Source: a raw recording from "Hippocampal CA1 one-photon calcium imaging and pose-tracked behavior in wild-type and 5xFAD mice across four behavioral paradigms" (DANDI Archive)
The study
The authors image dorsal CA1 in freely moving wild-type and 5xFAD (Alzheimer's model) mice in open fields and a contextual fear task, some with saline or MK-801, to ask how cells represent place, movement, objects and context.

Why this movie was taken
One of many sessions, not chosen for its content. A 6-month-old wild-type male explores a 44 x 44 cm arena with four fixed objects, day 3 of 4; no drug is listed. GCaMP6s (AAV, CAG promoter) brightens as calcium rises in neurons. Head-mounted miniscope, GRIN lens. Left: fluorescence, fixed contrast. Right: local dF/F above each pixel's 30th percentile, diffuse background removed, black 0 to white +12.2%; field-wide changes show only on the left. About 0.34 s per frame (10 averaged), 59.43 s, starting 5 s into the session; 2.12 µm pixels, each panel about 0.81 mm wide. Motion-corrected by the authors; compression leaves blocky texture. The animal is not shown. Scored visits: object 1 at 3.6-5.3, 13.5-14.0, 30.5-31.4, 51.1-53.7 s; object 3 at 19.5-20.1, 45.3-45.8 s; object 4 at 38.5-40.5, 42.3-42.8 s. Mean speed per 2 s: 1-22 cm/s.

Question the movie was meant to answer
Which CA1 cells change calcium during exploration, when, and does this relate to position, speed or object visits?

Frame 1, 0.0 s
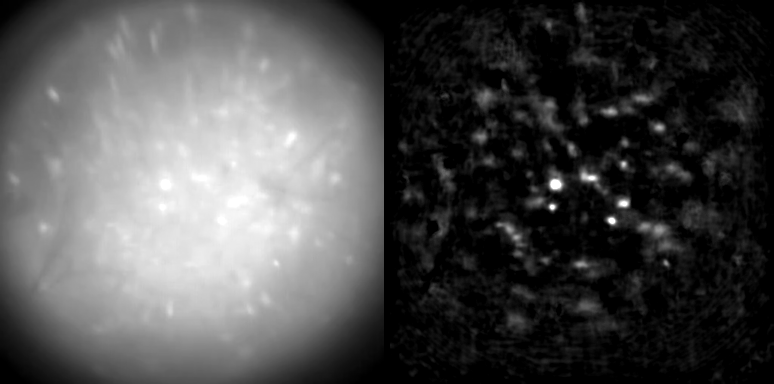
Dorsal CA1 is a thin sheet of pyramidal cells, interleaved with interneurons, that combines input from CA3 and entorhinal cortex. In rodents, many of its pyramidal cells are place cells: each stays nearly silent until the animal enters a particular part of the arena, then fires in bursts. Spikes and bursts open voltage-gated calcium channels, and GCaMP6s brightens as it binds the incoming calcium, then fades over about a second or more, so a transient outlasts the spikes that caused it. CAG is not selective for pyramidal cells, so cell type is uncertain here. The movie asks which cells activate as this wild-type mouse moves among four objects it has probably met on earlier days.

At this moment activity is sparse, as expected of CA1. About five compact, soma-like sources near the centre stand well above their own baselines, the strongest with a weaker neighbour just beside it, while most of the tissue stays near baseline. The fainter, blurred patches are probably out-of-focus cells or neuropil. The broad glow mixes resting GCaMP fluorescence with scattered light, crossed by dark lines that are probably blood vessels. No object visit is scored now, and one frame cannot show whether these cells are rising or decaying.

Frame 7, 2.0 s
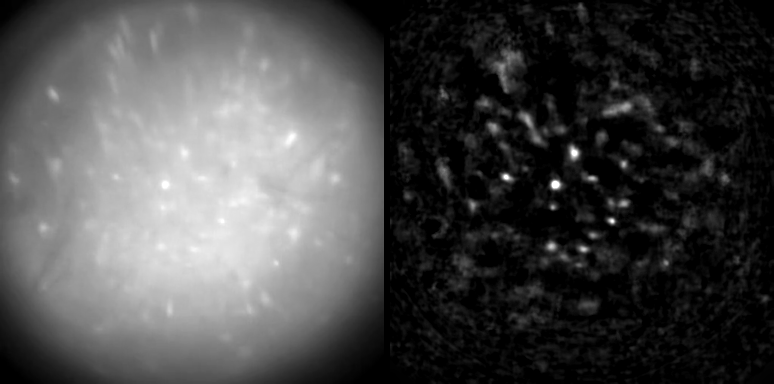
The active set of CA1 cells is turning over, with different cells peaking at different moments. Most of the cells lit at the start were already past their last strong burst: the small neighbour below the strongest cell and three others to its side fade gradually over the two seconds, as calcium is cleared and GCaMP6s releases it. The strongest cell is fading too: its rim loses more than a third of its signal, although its centre stays above the top of the dF/F scale and so hides the decline. Whether it is still firing at a lower rate cannot be told.

Meanwhile, a cell toward the lower part of the field rises within about 0.7 s, peaks near 1.0-1.3 s and is fading by 2.0 s. Two cells above and beside the strongest one climb from about 1 s, and another low in the field joins last. Place cells could hand over like this as the mouse moves, but its position is not shown and no visit is scored.

The whole-field glow also dims, probably because summed neuropil and out-of-focus activity is falling in a slow-moving mouse (about 5 cm/s), although bleaching or an optical change could contribute.

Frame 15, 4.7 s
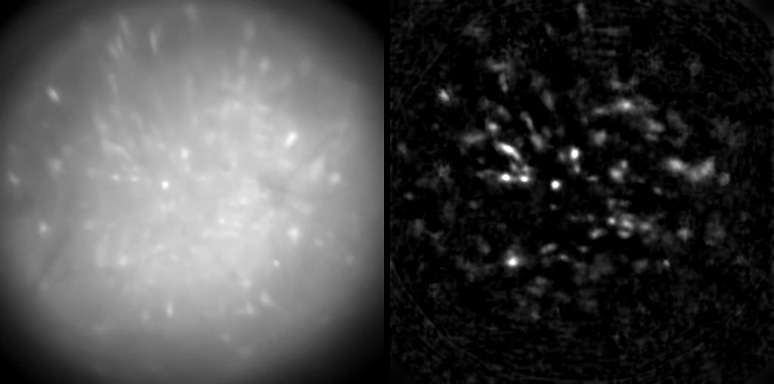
CA1 is recruiting a new set of cells around the mouse's arrival at object 1 (visit scored from 3.6 s), but most of them start before contact. A cell lower in the field and a companion directly below the bright cell above the strongest one climb between about 2.0 and 3.0 s, then both fade by 4.7 s. To the left of the strongest cell a cluster assembles in steps: one compact cell has been bright since about 1.3 s, the elongated source beside it begins at 2.0-2.4 s and strengthens again at 4.0-4.4 s, and a second compact cell joins sharply between 3.7 and 4.4 s, just after contact. The elongated source is probably one or more somata stretched by the lens. In that same interval a previously faint cell toward the lower left climbs steeply and stays bright, consistent with a burst of spikes.

Much of the cluster therefore starts one to two seconds before the visit, which fits location or approach along the wall, while the second compact cell and the lower-left cell are the ones whose rise matches contact. Returns to object 1 will test this. The original strongest cell is still fading slowly, perhaps prolonged by further spikes. A diffuse patch rising near the right edge is probably out-of-focus cells or neuropil.

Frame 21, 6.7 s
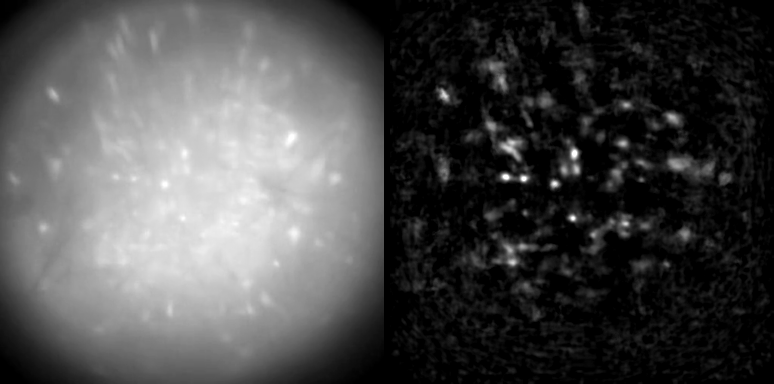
As the visit to object 1 ends (5.3 s) and the mouse leaves the wall for the centre of the arena (from 5.7 s), its CA1 ensemble gives way only gradually and new cells join. The lower-left cell stays bright until about 6.0 s, then has lost over a quarter of its signal by 6.7 s. The elongated source in the left cluster holds until about 5.7 s before dimming, while the two compact cells beneath it decline more slowly. Because GCaMP6s outlasts spiking, this lag does not show that the cells kept firing after the mouse left.

A compact cell below the centre, silent at 5.4 s, switches on by 5.7 s and is strongest around 6.0-6.4 s, consistent with a fresh spike burst. From 6.0 s, two neighbouring sources build beneath the persistently bright upper cell, near where the earlier companion faded. Their post-visit onset makes a response to leaving, a new location or faster movement more likely than contact itself.

The broad glow also rises by about 7% as the mouse speeds up from a mean of 4 to 11 cm/s. Higher population and neuropil activity during running is the likeliest cause, since the brightest steady cells do not brighten with it.

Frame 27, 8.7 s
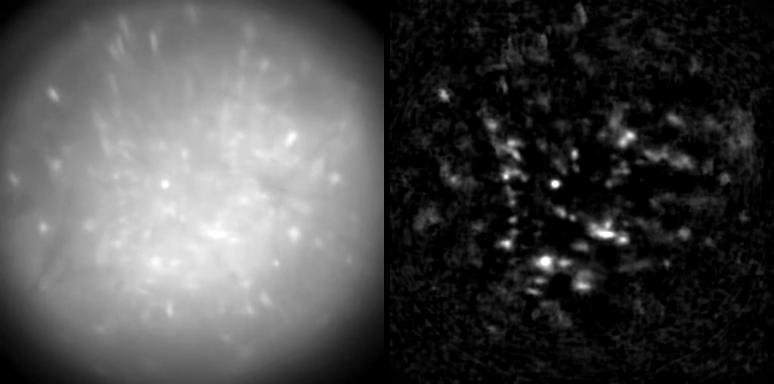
CA1 hands over to another ensemble while no object visit is scored, so object contact is unlikely to drive the new activity. The original strongest cell, which had been fading, brightens sharply from 7.4 to 7.7 s and stays high. That reversal points to a fresh spike burst, perhaps as conditions that drive it recur.

A group below and to the right of it appears at 7.7 s and is bright by 8.1 s. A compact cell lower in the field follows, climbing steeply between 8.1 and 8.4 s, with a broad, blurred neighbour that is probably out of focus. A source toward the upper right joins at about 8.4 s. This stagger suits cells driven one after another as location or speed changes, although recurrent network events could also recruit neighbours.

Meanwhile, the upper cell and the pair beneath it decay, as do the cell below centre and the left cluster's compact pair. The cluster's elongated source persists, well after the object 1 visit, which weakens a link to contact alone.

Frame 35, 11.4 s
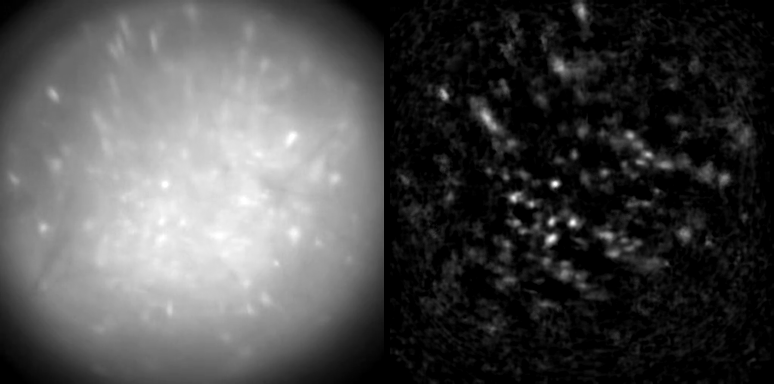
CA1 replaces most of the ensemble active at 8.7 s while the mouse is still between scored visits. The compact lower cell and the group below and to the right of the strongest cell hold until about 9.1 s, dim clearly by 9.7 s, then fade slowly, as expected if bursting stopped and calcium was being cleared. The strongest cell declines only gradually, so its renewed burst outlasts theirs or left a larger calcium load.

Recruitment comes in steps. By 9.7 s, two sources on the left join; the lower fades by 11.1 s while the upper strengthens. Between 10.4 and 11.1 s, two compact cells switch on below the strongest cell, and a third beneath them rises sharply by 11.4 s. Neighbours that start at different times suggest separately driven cells rather than one synchronous network burst.

An elongated upper-left source brightens more slowly, probably a soma or cluster stretched by the lens. Changing place or speed could drive this handover; object contact is unlikely.

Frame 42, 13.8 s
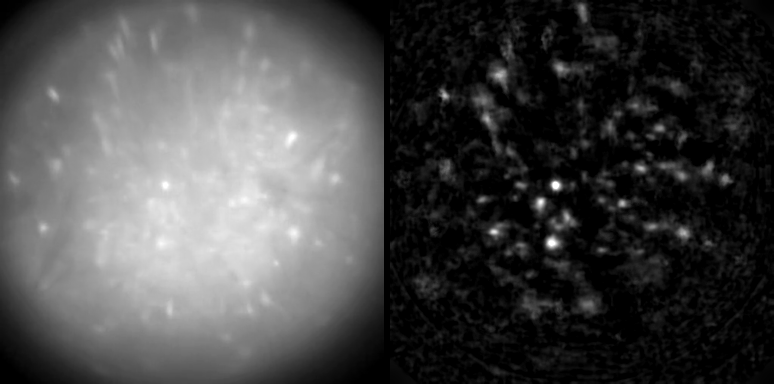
CA1 drops the cells it recruited around 11 s and reactivates its strongest cell as the mouse nears object 1 again (visit from 13.5 s). That cell fades until 12.1 s, then jumps by 12.8 s and stays bright, consistent with a third burst. The source beneath it also dims and then surges by 12.8 s. Its shape and centre shift slightly, so an overlapping neighbour may have taken over. A cell between them starts by 13.1 s and strengthens by 13.4 s, while the earlier compact pair and the upper-left elongated source weaken.

These onsets precede the visit, so approach, place or speed explains them better than contact. The cluster left of the strongest cell, prominent on the first visit, has not clearly returned by 13.8 s, and the lower-left source now brightening lies roughly 70 µm from the lower-left cell of that visit, so it is a different cell. The strongest cell is the one feature the two visits share: it was bright during both, though on the first it was decaying rather than freshly bursting. The mouse now reaches the object within the central zone rather than along the wall, which could explain why its CA1 ensemble differs. The broad glow dims, probably as summed neuropil activity falls, although an optical change could contribute.

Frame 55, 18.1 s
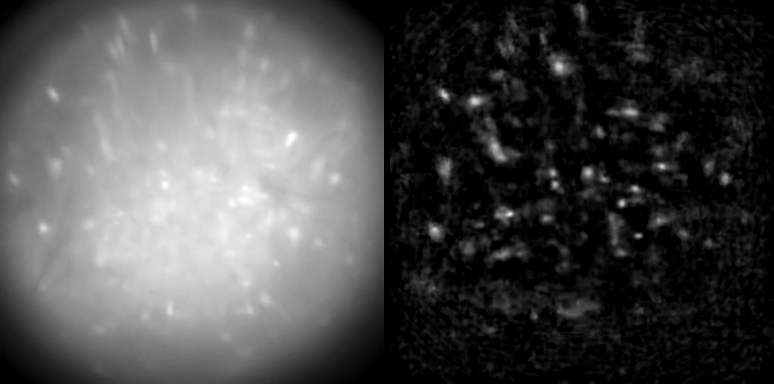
CA1 shifts its activity from the central cells to a group on their right after the mouse leaves object 1 (visit ended 14.0 s). The strongest cell and the bright cell below it hold until about 14.4 s, then fade at different rates, as expected if their bursts stopped and calcium was being cleared. The lower one drops quickly by 15.1 s. The strongest decays slowly, still well above baseline at 16.1 s, when a close neighbour becomes visible on its flank, and down to about half by 18.1 s.

To their right, one compact cell strengthens by 14.4 s. An elongated source and others below it are prominent by 16.1 s, then mostly weaken. An upper cell, already active, brightens sharply between 14.4 and 15.1 s and stays active to 18.1 s, suggesting continued spiking or a large calcium load. Sources at the far left and upper left join by 17.5-18.1 s, before the next visit.

The first visit's compact pair on the left does not return. A source about 20 µm from that cluster's elongated member does peak near 15.8 s, after contact, but it is probably a different cell. Most of the object 1 ensemble is therefore not repeated, and position or speed remains a plausible driver. The broad glow fluctuates and ends modestly higher, probably from neuropil.

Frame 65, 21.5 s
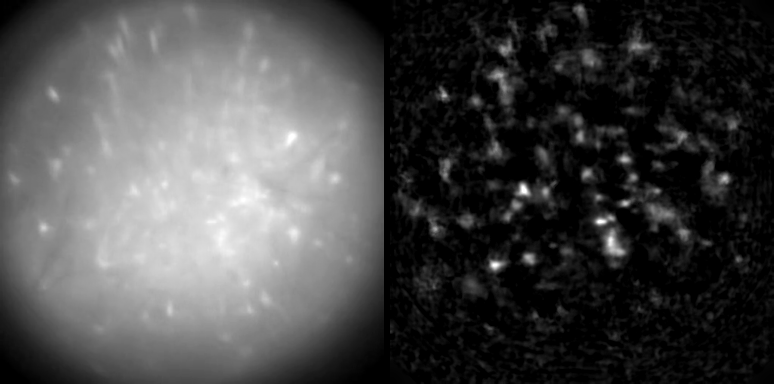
CA1 passes through two ensembles around the first visit to object 3 (19.5-20.1 s), neither clearly locked to contact. A compact cell near the centre, already weakly active, brightens sharply by 18.8 s, together with a column of sources below and to its right and an elongated source above it. This burst-like rise precedes the visit, so approach, place or speed may drive it. The column and upper source weaken by 19.8 s, while the central cell fades only slowly, probably through further spikes or slower calcium clearance. A small neighbour beneath it climbs steadily from about 18.1 s and peaks at 20.1 s, as the visit ends, then halves by 21.5 s. Its rise began more than a second before contact, so it too looks more like approach or location than touch.

Between 20.8 and 21.5 s, after the visit, a second set surges: a left-of-centre cell faintly active since about 20 s, the column's lower end, a compact cell just above it, and a lower-left cell. Departure or a new location could recruit them. The broad glow dims, probably with summed neuropil activity, although optical change could contribute.

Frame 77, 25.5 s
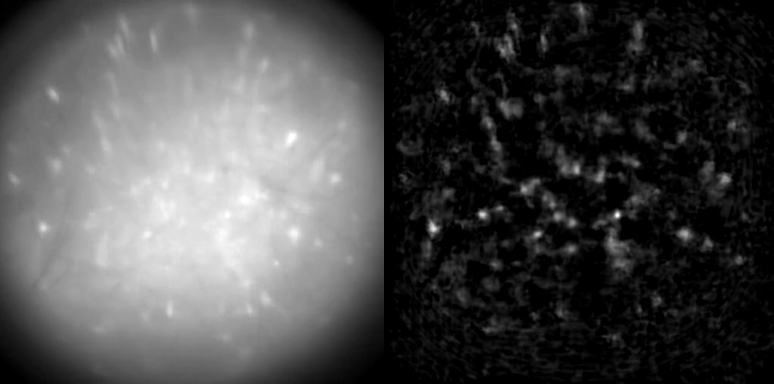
CA1 keeps part of the post-object-3 ensemble active for about two more seconds, adds a second group, then lets most of it decay. No visit is scored, so place or movement is a likelier driver than contact. The lower-left cell fades first, while the column's lower end stays bright to 23.5 s and appears broader, perhaps because overlapping cells join. It declines clearly from 24.8 s, so its cells probably spiked longer than the lower-left cell.

A row of two compact sources further left, barely active at 22.2 s, climbs by 23.5 s, and its outer cell stays bright through 24.2 s. A central source near the column's top peaks at about 23.5 s, then fades. The left-of-centre cell holds to about 24.5 s before blurring and dimming. By 25.5 s, a small source above the column's lower end and a far-left cell stand out.

The broad glow rises by about 5% while discrete sources weaken. The mouse is making its fastest run of the minute (mean 22 cm/s over 24-26 s, against 7-8 before), so more diffuse neuropil activity during running is a good explanation; steady bright cells keep their contrast, which argues against a loss of focus.

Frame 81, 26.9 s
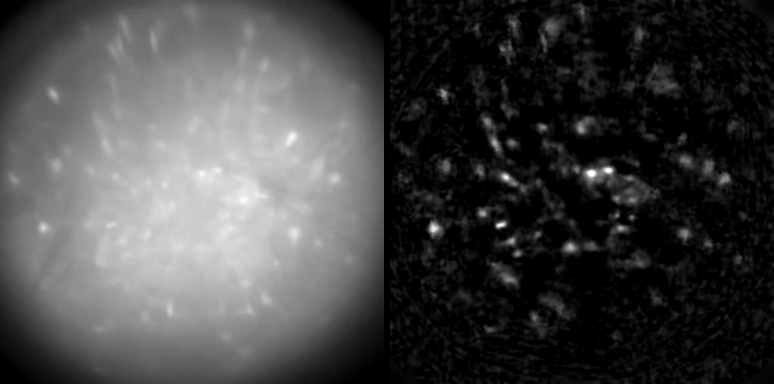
CA1 starts a fresh ensemble as the last of the post-object-3 activity drains away, with no visit scored and the next more than 3 s off. The mouse has just slowed sharply along the wall, from a mean of 22 cm/s to 5, so a new place or the change of speed is a likelier driver than contact. A compact central cell climbs steeply between 25.9 and 26.2 s and is bright by 26.5 s, consistent with a spike burst. Its close neighbour, a few tens of micrometres away, follows about 0.3 s later and is strong by 26.9 s. That lag suggests separately driven cells, though one shared input could recruit both.

A cell below them peaks near 26.5 s, while a small left-hand source switches on by 26.5 s and another above it by 26.9 s. The upper one lies exactly where a compact cell of the first object 1 visit's left cluster was active, so that cell can fire away from contact; the mouse was beside a wall both times. The column's lower end and the small source above it fade, as expected when calcium is cleared.

The broad glow dims by about 7% as the mouse slows, consistent with falling population and neuropil activity. Steady bright cells keep their contrast, so a focus shift is unlikely to have produced the onsets.

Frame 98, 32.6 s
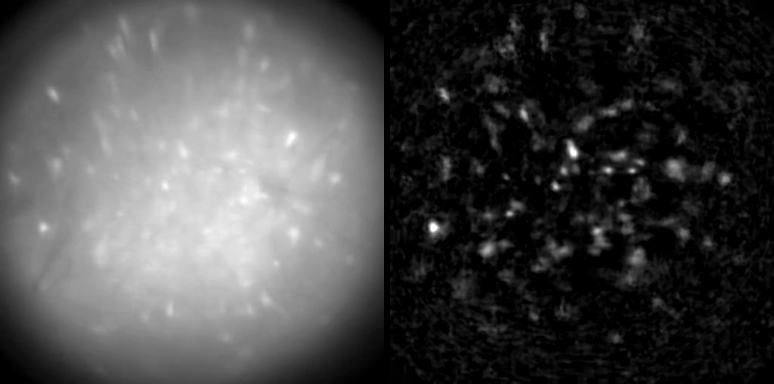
CA1 dismantles its central ensemble before the mouse reaches object 1 again (visit 30.5-31.4 s, in a corner), then reuses spots that were active around earlier object 1 visits. The bright central pair decays unequally: the left member weakens by 28.9 s, while its neighbour persists past 29.5 s before dimming, so their spiking or calcium loads probably differed. At 28.2 s the second compact cell of the first visit's left cluster switches on beside its partner, more than 2 s before contact, then fades.

A lower-left source builds by 28.9 s, peaks near 29.5 s and fades through the visit. Two upper sources also rise before contact, so approach, position or speed explains them better.

Between 30.6 and 31.6 s, during contact, a compact cell climbs steeply within about 6 µm of the original strongest cell. It is that cell or a closely overlapping neighbour. An elongated cell above it surges from about 31.2 s, overlapping the bright upper cell of the first visit. The compact cell fades by 32.6 s while the elongated one stays bright. This is the clearest sign so far of activity returning with object 1, although the corner itself could be what the cells signal.

By 32.6 s blurred sources appear lower down as the broad glow rises and the mouse speeds up, probably neuropil or out-of-focus cells.

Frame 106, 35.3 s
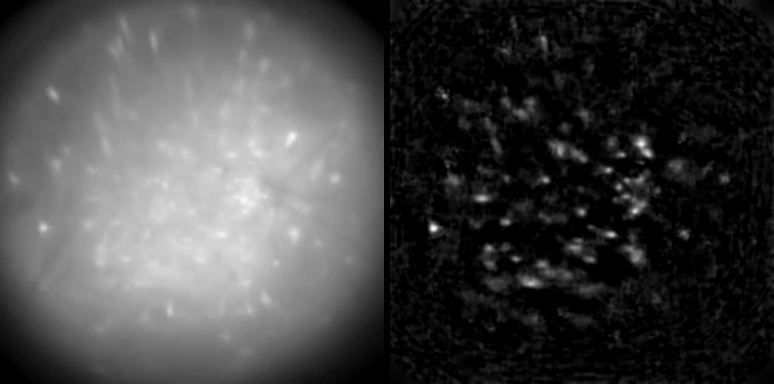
CA1 turns over its post-object-1 ensemble in steps while no visit is scored and the next is more than 3 s away, so place or running speed is a likelier driver than contact. The elongated cell recruited around that visit fades steadily to 33.9 s, as expected if spiking stopped and calcium was being cleared. By 34.2 s a broader group lies close to its position, probably overlapping neighbours rather than the same cell.

A lower-left source surges by 32.9 s and a companion joins by 33.6 s; both weaken by 34.9 s. To the right of centre, a small group strengthens at 32.9 s, and a compact cell below it is bright by 33.6 s, then declines slowly. These join during a run (mean 17 cm/s over 32-34 s). Above them, an adjacent pair rises clearly by 34.9 s and is strong at 35.3 s, when a new left-hand source and another low in the field also stand out. By then the mouse has slowed to about 3 cm/s, so CA1 keeps recruiting cells as locomotion winds down.

The broad glow peaks near 33.6 s, during the run, and has dropped about 6% by 35.3 s. Falling population and neuropil activity as the mouse stops is the likeliest reason.

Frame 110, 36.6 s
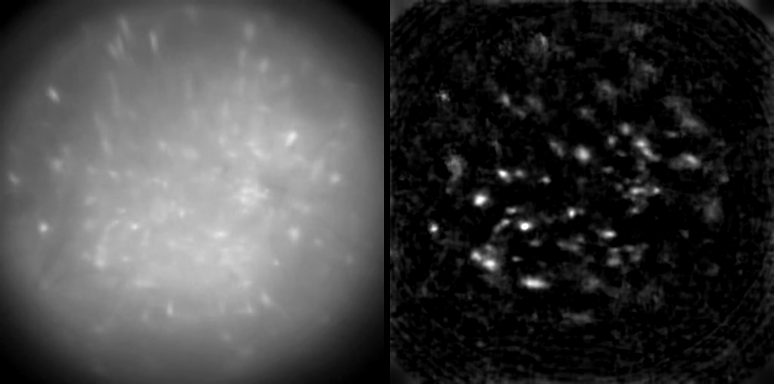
CA1 moves its strongest activity to cells left of centre while the mouse is almost still beside a wall (mean 3 then 1 cm/s), about 2 s before the object 4 visit at 38.5 s. With so little movement, neither running speed nor a changing position explains the turnover well. A maintained location, turning of the head, sniffing toward the object or internally generated hippocampal activity could. The left-hand cell that stood out at 35.3 s keeps brightening to 36.6 s, suggesting continued spiking. A compact cell above it and to its right switches on by 35.9 s. Another below and to its right, absent then, appears at 36.3 s and is among the brightest at 36.6 s, as expected from a fresh burst. A lower-left cell climbs more gradually and gains a neighbour by the end. These separate onsets argue against one synchronous burst.

Near the upper centre, one of two adjacent sources becomes a bright, compact cell as the other fades. The right-hand pair weakens, probably as calcium clears, while one source in the group below it strengthens at 36.6 s. The broad glow keeps dimming, as expected if population and neuropil activity fall when the mouse stops, although part of the decline could be optical.

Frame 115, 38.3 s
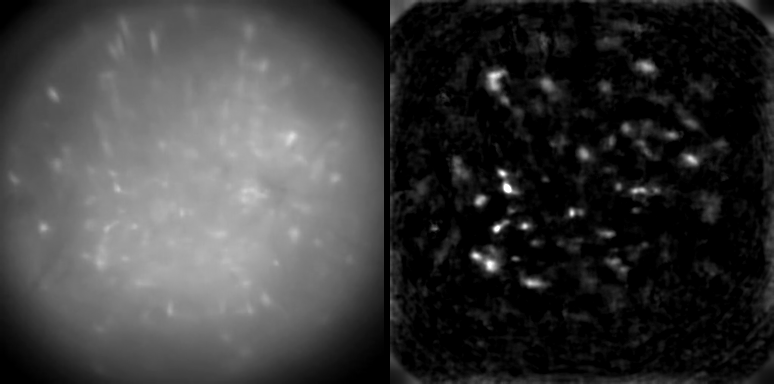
CA1 extends its left-of-centre ensemble by recruiting one neighbour after another while the mouse barely moves (mean 1 cm/s), until about 0.2 s before it is scored at object 4 (visit from 38.5 s). All these onsets precede scored contact, and a fast approach cannot account for them. A maintained place beside the object, attention to it or internally generated activity fits better; in head-fixed mice, CA1 place cells go on encoding location during immobility [PMC13400744]. An elongated source brightens first, beside the compact cell that was strongest at 36.6 s. It climbs to about 37.3 s and outlasts that cell, which fades steadily, probably as bursting stops and calcium is cleared. A cell farther up, undetectable at 37.3 s, then appears at 37.6 s and is among the brightest by 37.9-38.3 s, a rise consistent with a fresh spike burst. The adjacent left-hand cell decays slowly meanwhile.

Higher up, a broad, blurred source switches on by 36.9 s and stays active, and another toward the upper right strengthens from 37.3 s; both are probably out-of-focus somata. The broad glow keeps falling across the whole field, even as single cells burst, so diffuse activity drops with locomotion while sparse somatic activity does not. Steady bright cells also lose some contrast, so part of the fall may be optical.

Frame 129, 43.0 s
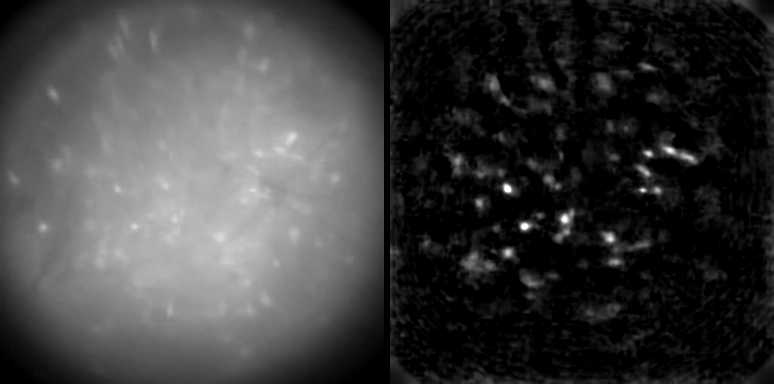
CA1 holds one cell active across both visits to object 4 (38.5-40.5 and 42.3-42.8 s) while its neighbours change and the mouse stays nearly motionless by the wall (1-2 cm/s). The late cell from before contact saturates the dF/F scale throughout, but its raw fluorescence peaks near 40.3 s, as the first visit ends, falls by about a quarter in the gap and levels off around the second visit. It probably kept spiking through the first visit and then eased. Rising before contact and lasting through stillness, it fits a place field near the object, or a signal of proximity, better than touch. Its small companion just above fades.

A right-hand cell is the clearest to build during the first visit: weak at 38.6 s, bright by 39.3 s. By 41.3 s its neighbours form a chain, probably of overlapping somata. The compact cell that had been fading since 36.6 s surges at 39.6-40.3 s and again from 42.6 s, so it bursts late in both visits. A cell below centre peaks near 41.3-42.3 s. The lower-left pair decays. Around the second visit, two further cells switch on between 42.3 and 43.0 s, one near the centre and one lower left; neither brightened on the first visit, so contact alone does not explain them.

The broad glow reaches its lowest level of the minute at 38.9-41.0 s, nearly a quarter below its level in the last run, and starts to recover from about 41.6 s.

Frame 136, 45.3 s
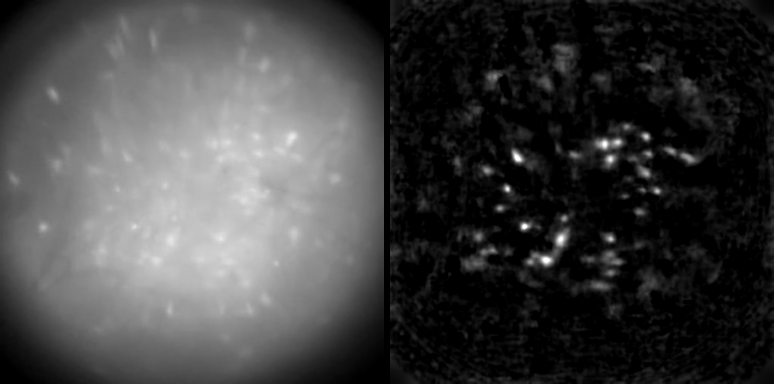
CA1 swaps its object 4 ensemble for a new one in the last second before the mouse reaches object 3 (visit from 45.3 s), as it starts moving again (mean 2 then 6 cm/s). The two brightest left-of-centre cells fade gradually after about 43.3 s, including the one held through both object 4 visits, as expected if spiking stops once the mouse leaves. This fits a place or proximity signal. The central cell that joined around the second visit fades sooner, by 44.3 s.

To the right of centre and above, a cell switches on by 44.0-44.3 s. Its neighbours join by 44.7 s, and the group is bright by 45.0 s. A left-hand cell climbs from 44.7 to 45.3 s. Below centre, an elongated source and a compact companion surge between 44.7 and 45.0 s, probably overlapping somata firing together. The companion sits within a few micrometres of the lower cell that burst at 8.1-8.4 s, when no object was being visited, so it is probably the same cell. All these rises precede scored contact, so approach, place or movement fits better than touch; a match to the first object 3 ensemble is uncertain.

The broad glow rises as the mouse sets off, consistent with stronger population and neuropil activity during locomotion.

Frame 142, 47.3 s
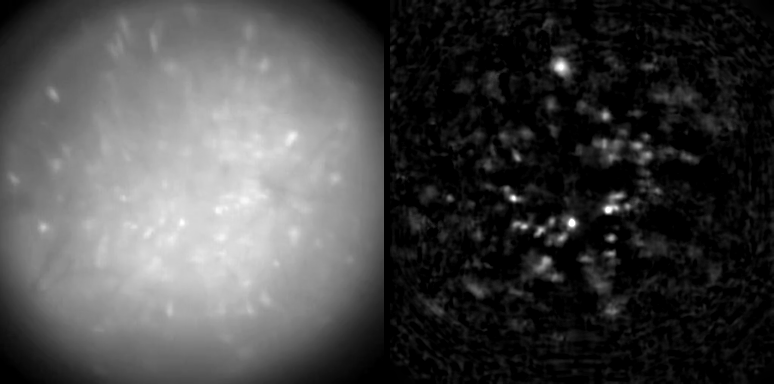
CA1 replaces its approach ensemble in steps as the mouse finishes its brief visit to object 3 (ended 45.8 s). The right-of-centre group, the left-hand cell and the elongated source with its companion are already near their peak at contact and fade over the next 1-2 s, as expected if bursting stopped and calcium was being cleared.

A row of sources lower on the right emerges at 46.0 s, just after contact, and its inner cell dominates by 47.0 s. On the left, a cell rises at 46.0 s and is bright by 46.3 s. Beside the fading elongated source, a compact cell switches on at 46.7 s and is among the brightest by 47.0 s, consistent with a fresh spike burst. A large, blurred source near the top surges from 46.7 s, probably an out-of-focus soma.

The first object 3 visit was also followed by new recruitment, which suits departure, place or speed better than touch, though shared cell identities are unconfirmed. The broad glow stays high and strengthens in the lower half, probably from neuropil, though focus could contribute.

